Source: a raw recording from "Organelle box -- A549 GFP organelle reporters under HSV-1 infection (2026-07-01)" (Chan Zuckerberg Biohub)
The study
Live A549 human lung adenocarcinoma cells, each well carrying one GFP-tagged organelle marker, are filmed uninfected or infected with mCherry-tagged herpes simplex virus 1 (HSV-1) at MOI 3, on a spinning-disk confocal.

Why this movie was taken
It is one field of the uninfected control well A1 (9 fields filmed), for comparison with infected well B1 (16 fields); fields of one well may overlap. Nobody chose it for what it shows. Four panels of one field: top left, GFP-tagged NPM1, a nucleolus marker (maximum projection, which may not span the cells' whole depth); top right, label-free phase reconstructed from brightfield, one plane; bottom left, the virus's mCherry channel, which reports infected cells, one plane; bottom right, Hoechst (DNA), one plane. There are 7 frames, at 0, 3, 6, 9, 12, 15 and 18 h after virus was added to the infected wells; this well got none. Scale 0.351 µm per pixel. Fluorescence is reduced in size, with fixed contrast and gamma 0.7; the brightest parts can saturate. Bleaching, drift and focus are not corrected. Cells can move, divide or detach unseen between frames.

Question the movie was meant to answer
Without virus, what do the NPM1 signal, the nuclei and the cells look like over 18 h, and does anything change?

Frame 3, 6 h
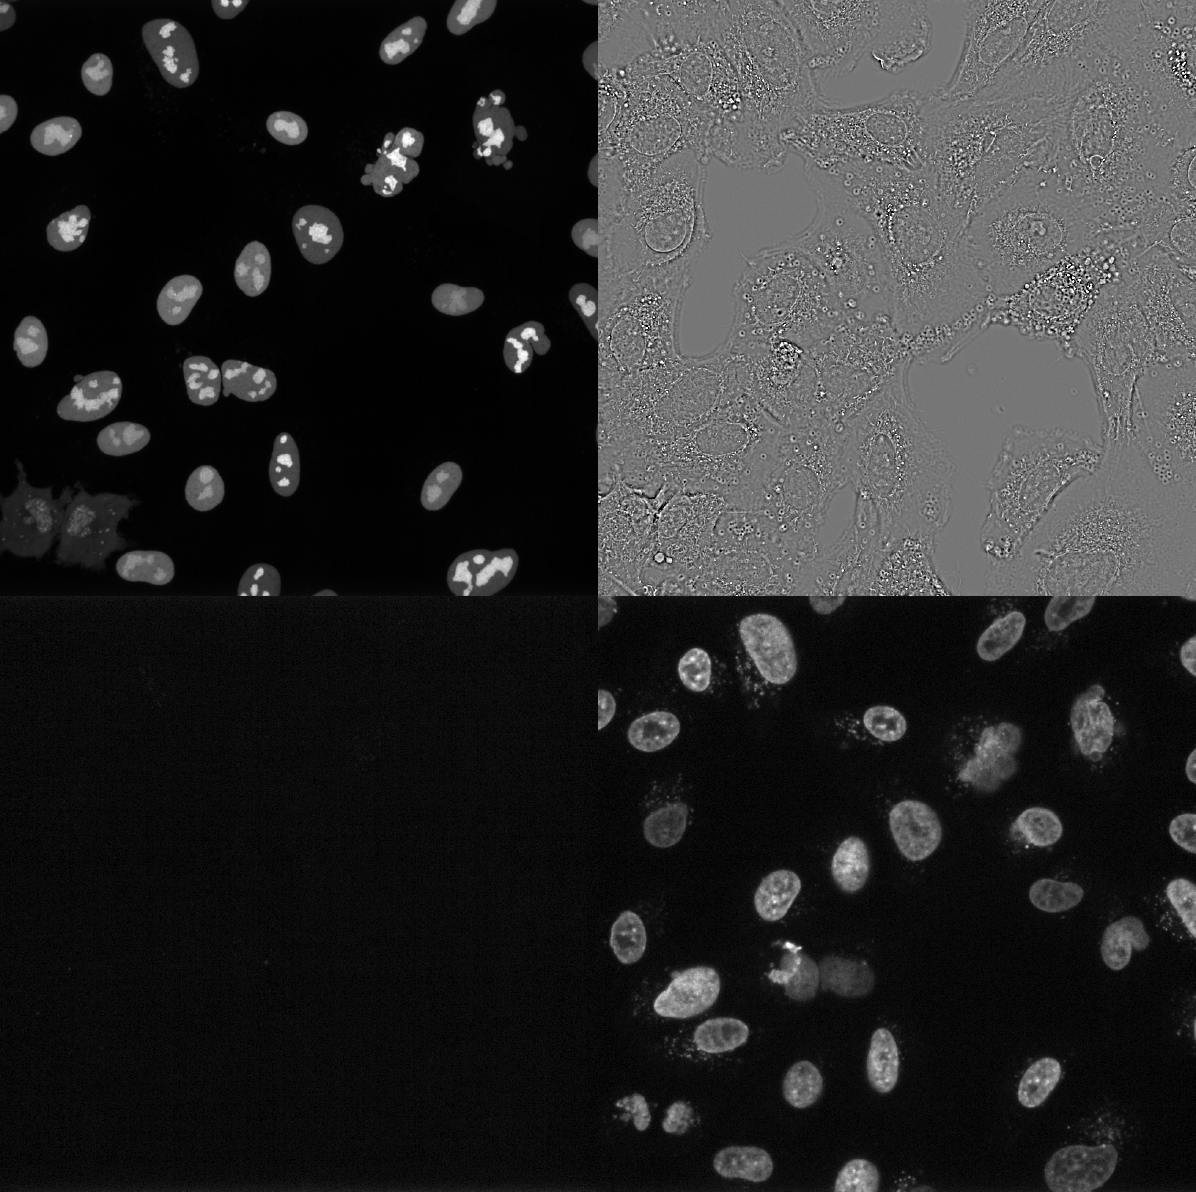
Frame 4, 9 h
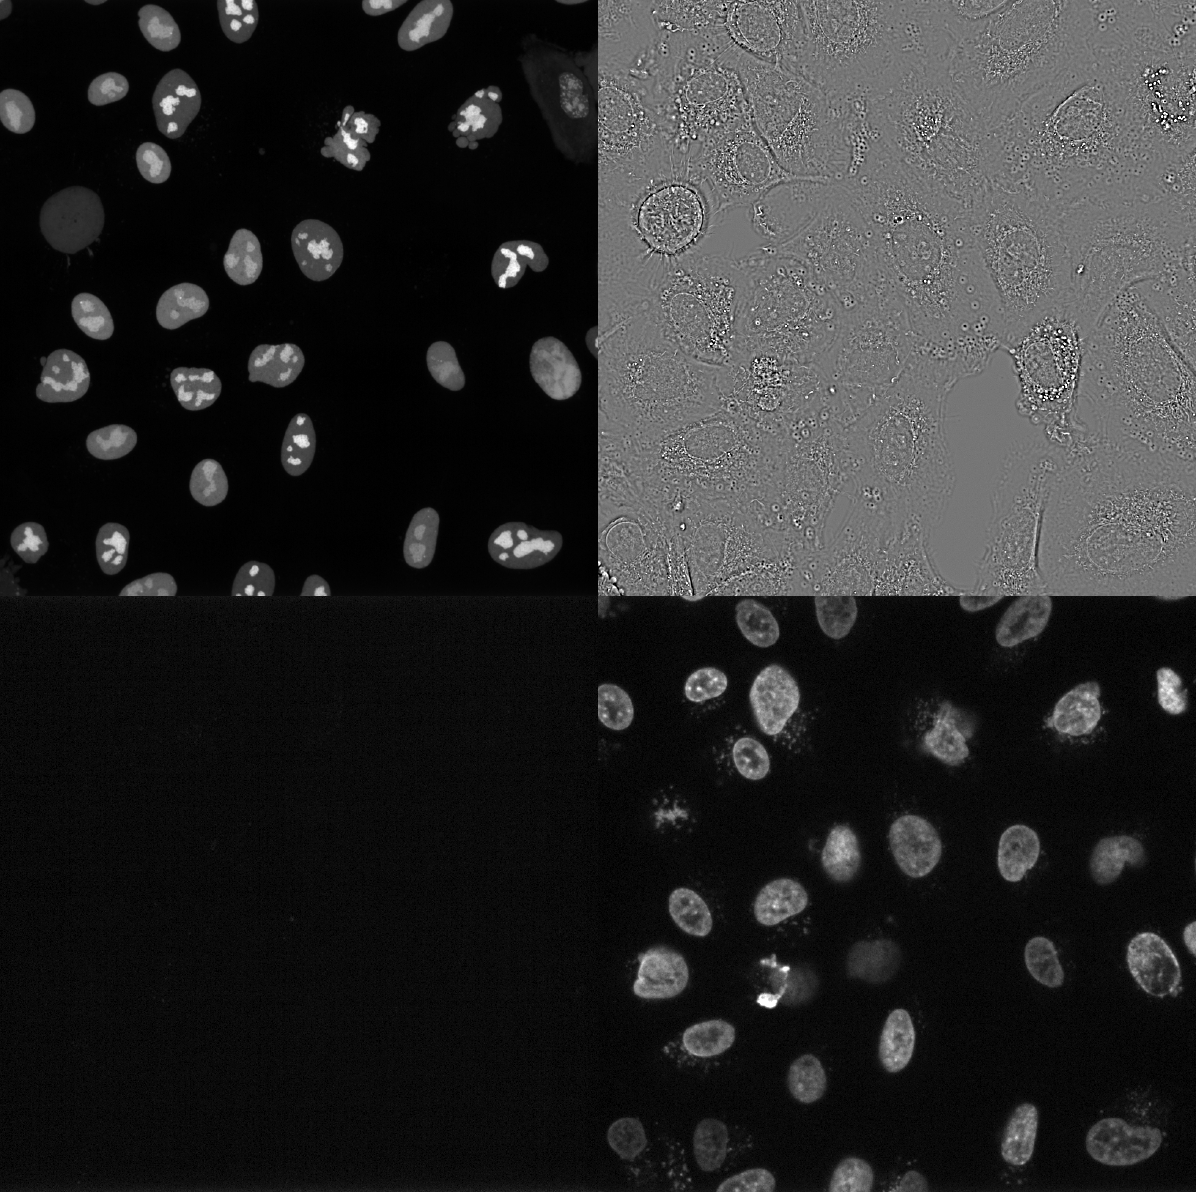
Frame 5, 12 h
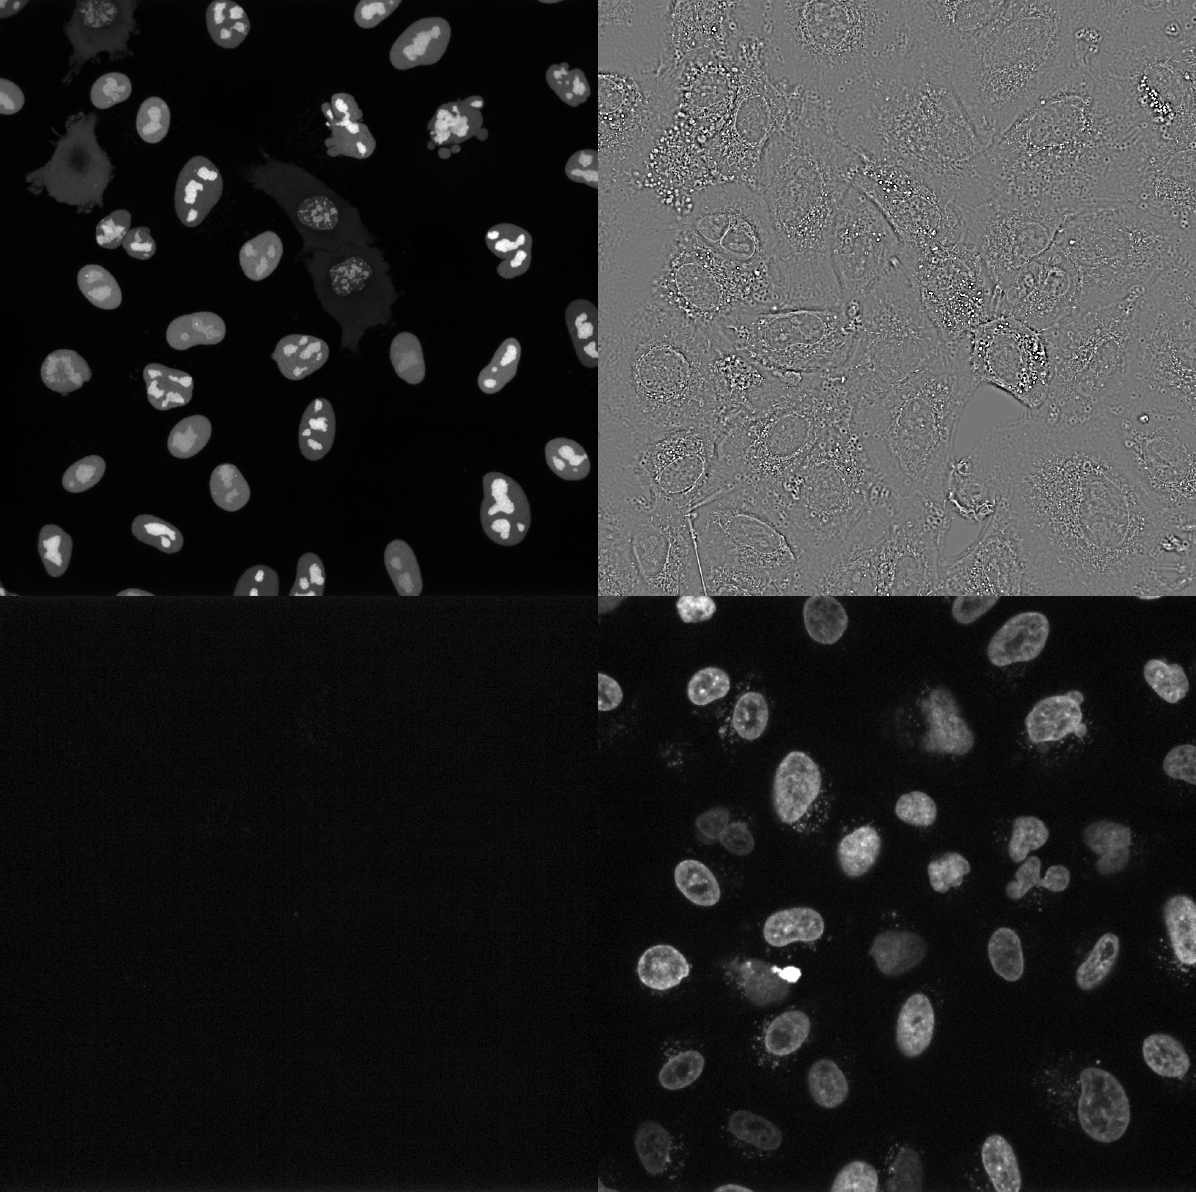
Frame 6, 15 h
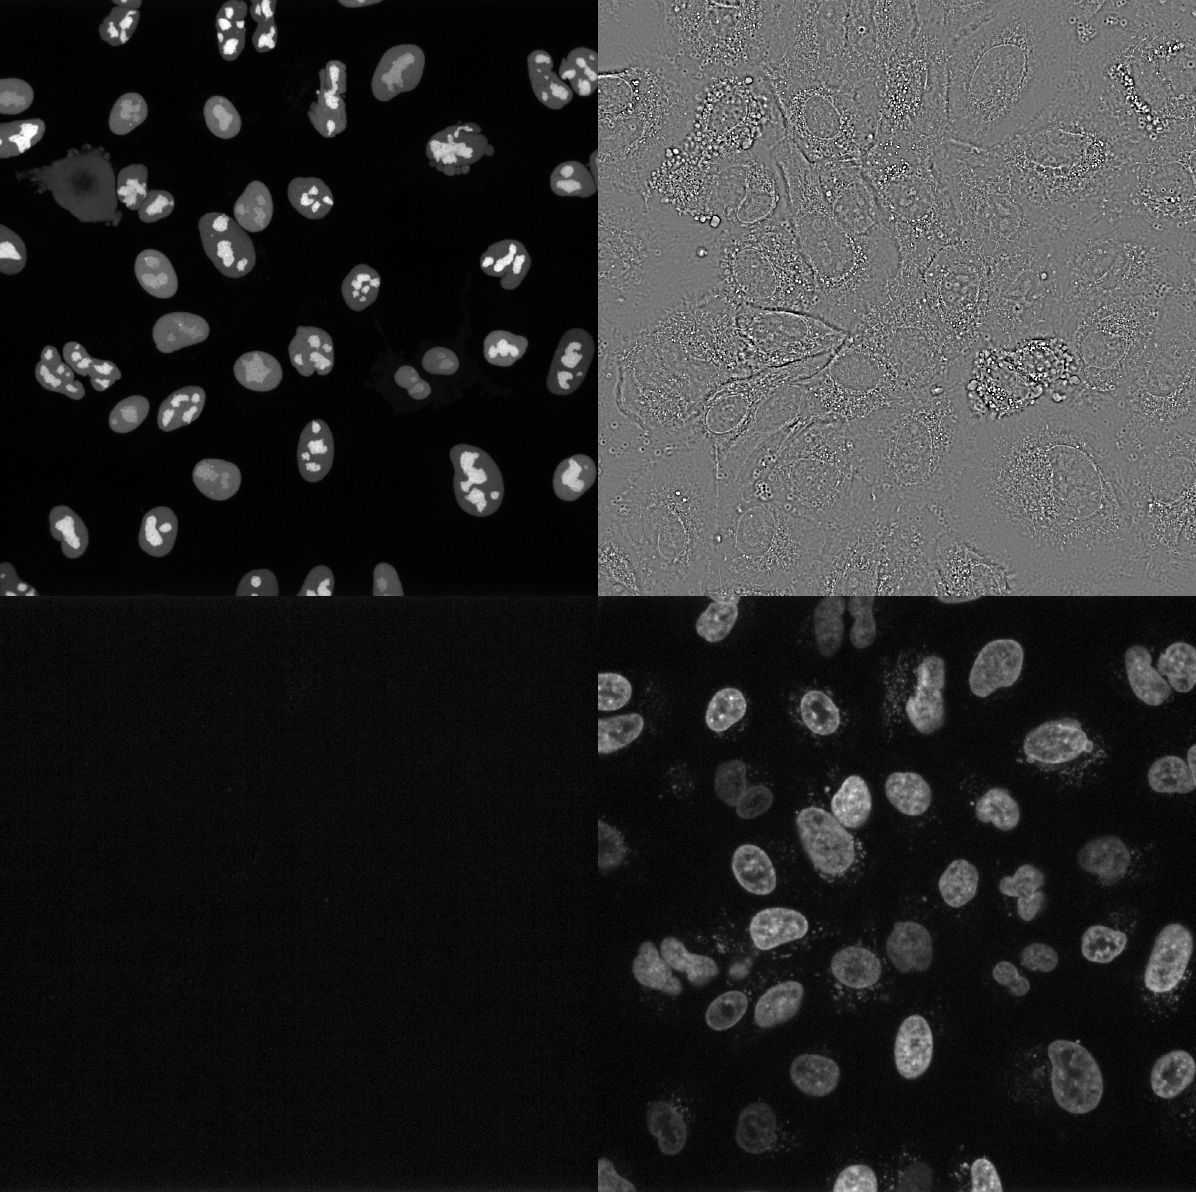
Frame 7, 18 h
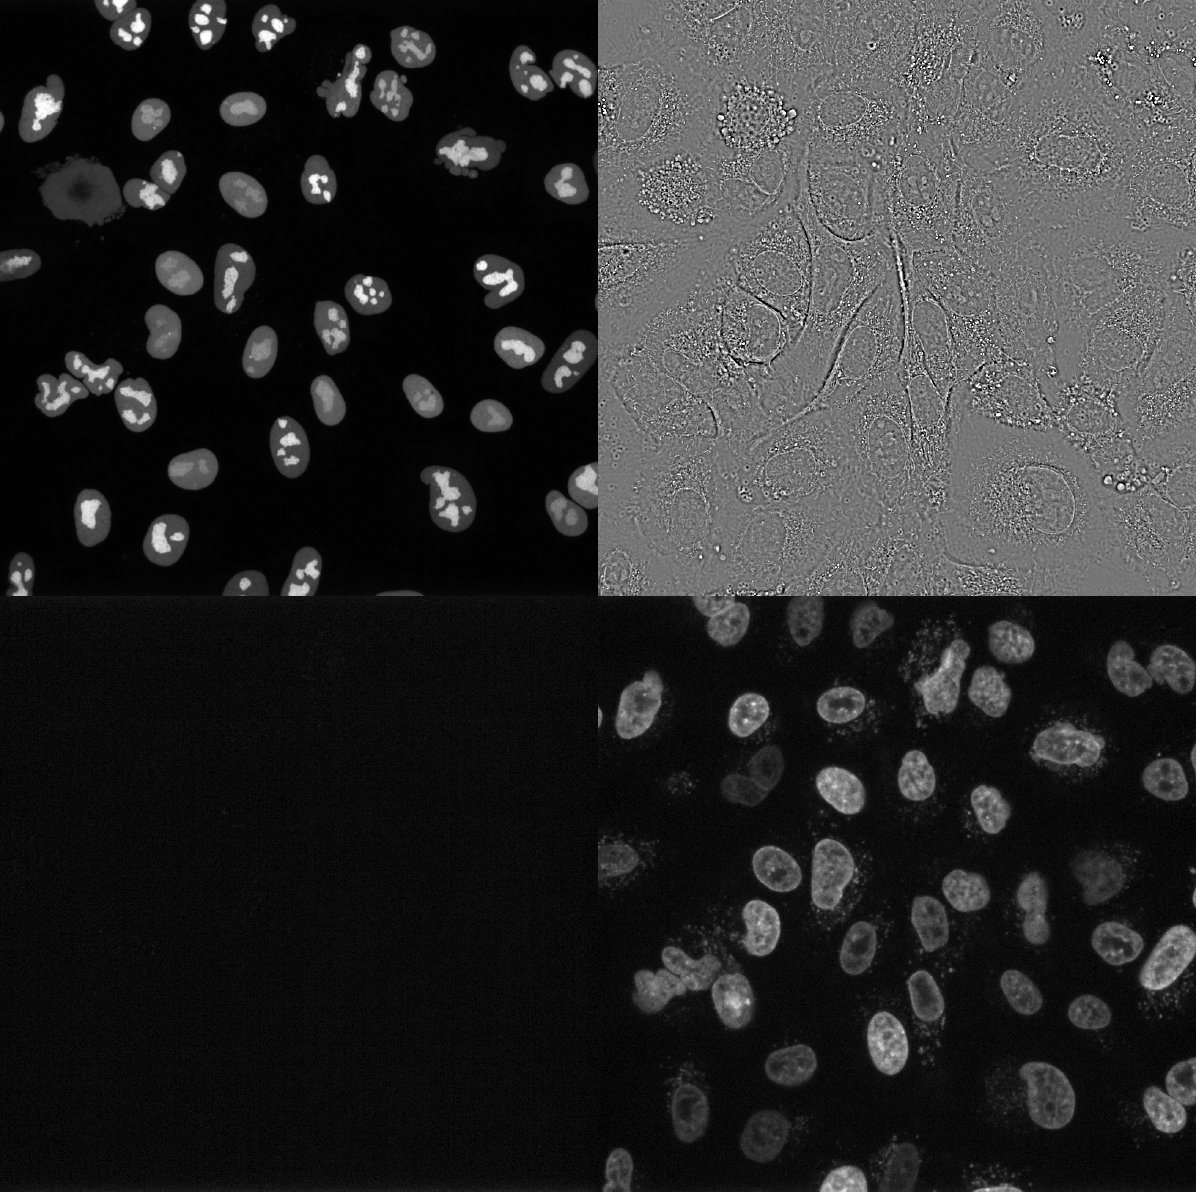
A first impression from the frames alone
A probable anucleate daughter keeps all its NPM1 diffuse for at least 6 h and forms no nucleolus-like bodies, next to a probably binucleate sister. Seen: a rounded cell at 9 h has even NPM1 and condensed DNA. From 12 to 18 h a spread, granule-rich cell near the same place holds smooth NPM1 about as bright as in the mitotic cell, with an NPM1-poor centre and no clear Hoechst-stained nucleus. Two small nuclei, new at this place, touch beside it from 12 to 18 h, with bright nucleoli and dark cytoplasm. Most other presumed sister nuclei separate within one or two intervals, so these two may share one cell. Known: NPM1 assembles with rRNA and is imported into nuclei. Inference: one daughter received both chromatin masses and the other none, giving a natural enucleation with an internal control. If so, dispersed NPM1 is stable for hours, and leaving mitosis does not make it condense without nuclear chromatin or new rRNA. The dark centre may be a granule or centrosome cluster that excludes NPM1.

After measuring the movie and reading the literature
Daughter without nucleus keeps nucleolar protein dispersed
In one uninfected lung cancer cell culture, one cell that was probably produced by a faulty division had no visible nucleus, and for at least 6 hours the nucleolar protein NPM1 stayed evenly spread in it, while two neighbouring new nuclei had gathered theirs into nucleoli.

The decisive tests cannot be run here: division between frames was not seen, Hoechst is one plane, there is no membrane or viability marker, and nothing separates missing rRNA from dilution. The claim therefore concerns one cell in one of four uninfected fields.

When a cell divides, its nucleoli dissolve and NPM1 fills the cell; daughters then return it to their nuclei. At 9 h a rounded mitotic cell near the left edge has even NPM1. At 12 h, ten of ten other nearby nuclei are accounted for by position, and two small touching nuclei are new. Beside them lies a large spread cell with smooth NPM1. In three of three frames it contains no nucleus-sized Hoechst signal (29-96 px, against 638 px for the mitotic chromatin). Off-focus nuclei elsewhere still show as haze, but a small DNA remnant is possible.

NPM1 in this cell does not fall over 6 h (0.093, 0.096, 0.099; mitotic cell 0.080), and a spot test that finds nucleoli in four of four nuclei finds none. Around the two new nuclei NPM1 reads 0.002-0.003; elsewhere presumed daughters lose most cytoplasmic NPM1 in 3-6 h.

Several results count against a simple account. The projected NPM1 is higher than in the mitotic cell. Other nuclei are as dim as the pair, so dimness marks lineage only weakly. The dark centre has slightly raised Hoechst. Its puncta resemble those beside ordinary nuclei, so an organelle cluster is my inference.

Of five followed mitoses, one ended this way. A_1_6 shows a similar trio, but it is cut by the edge and its clustered Hoechst fails the automatic nucleus-free test. It is only a possible repeat.

Could processing have produced it? A maximum projection would tend to reveal bright bodies rather than hide them, although a thick diffuse signal and the size reduction could mask small ones. It cannot remove a nucleus from the separate Hoechst image, but a single Hoechst plane could miss a small one. Three-hour sampling could hide an immigrant cell.

The best explanation is a misplaced cleavage that left one cytoplast; three-way cleavage is the main rival. The observation is confirmed, enucleation from this mitosis is likely, and the binucleate sister is roughly even odds. That missing chromatin or rRNA keeps NPM1 dispersed is untested.

The nearest paper opened describes induced cytoplasts that spread (PMC7500557); NPM1 droplets are known to take up rRNA and arginine-rich partners. What remains is one probable spontaneous case with NPM1 in view. Filming every few minutes with histone and membrane markers, and induced cytoplasts, would settle it.

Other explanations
1. Three-way cleavage: two nucleated daughters staying side by side plus an anucleate third. For: a membrane between the nuclei cannot be excluded. Against: large fragment. About 0.2; same NPM1 observation.
2. Immigrant diffuse cell from beyond the left edge plus an ordinary division. For: 3 h gap, near the edge, dimness not unique, NPM1 brightness non-specific. Against: coincidence; no confirmed anucleate body in 3 other fields. About 0.12.
3. A nucleus off-plane or a nucleus excluding NPM1 in the dark centre. For: deep hole even in a maximum projection, slightly raised Hoechst. Against: blob 29-96 px; off-focus nuclei elsewhere still give haze; no nuclear outline in phase; a nucleated cell shows a similar dark area beside its nucleus. About 0.1. A micronucleus-sized remnant is not excluded.
4. Dying cell. For: blebs, coarse granules; the A_1_6 body shrinks. Against: 6 h without loss of NPM1-GFP, so not leaky. Decline without leakage is compatible with the main reading and untested.
5. Prolonged mitosis. Against: spread, no condensed chromatin.
6. Display or projection artefact. Against: neighbours in the same frames are normal; see full report.

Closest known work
Nearest opened: PMC7500557 (passages read). Human HT1080 and rat REF52 cytoplasts made with cytochalasin D and centrifugation spread within 3-5 h. Same: spread nucleus-free cells. Differs: induced, not from mitosis; NPM1 not followed in the passages read. Left as new: one probable spontaneous case with NPM1 visible for 6 h.
PMC5438690 (passage read): cytokinesis failure in tumour spheroids gives binucleate G1 cells. Differs: no anucleate partner in the matched passage.
PMC4032110 (passages read): nucleolar proteins including NPM1/B23, displaced in mitosis by Ki-67 loss, still return to nucleoli. Differs: those cells have nuclei.
PMC4786410 (passages read): NPM1 forms droplets with arginine-rich peptides and rRNA. Explains, does not test, a cytoplast.
PMC6406873 (passages read): spindle position guides cleavage; no anucleate daughter in passages read.
PMC9957731 and PMC1853238: opened, no match for the words searched.
Anucleate daughters after spindle mispositioning are remembered from the wider literature, but not found with these tools.

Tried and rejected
- A_1_6 as a confirmed repeat: withdrawn to possible, because the Hoechst-blob test (368-649 px) does not call it nucleus-free.
- Hoechst dimness as a strong lineage mark: weakened.
- NPM1 brightness as proof of ancestry: other diffuse cells have similar grey levels (about 30-41).
- NPM1 or Hoechst mass balance: projection and single plane do not conserve amount.
- Hoechst sums at 15-18 h: contaminated by touching nuclei.
- A_1_0 sliver, A_1_0 18 h diffuse cells (one frame, Hoechst seen) and A_1_3 edge fragment as repeats.
- Infected fields as controls.
- A_1_6 sphere automatic area at 12 h: merged with neighbours.

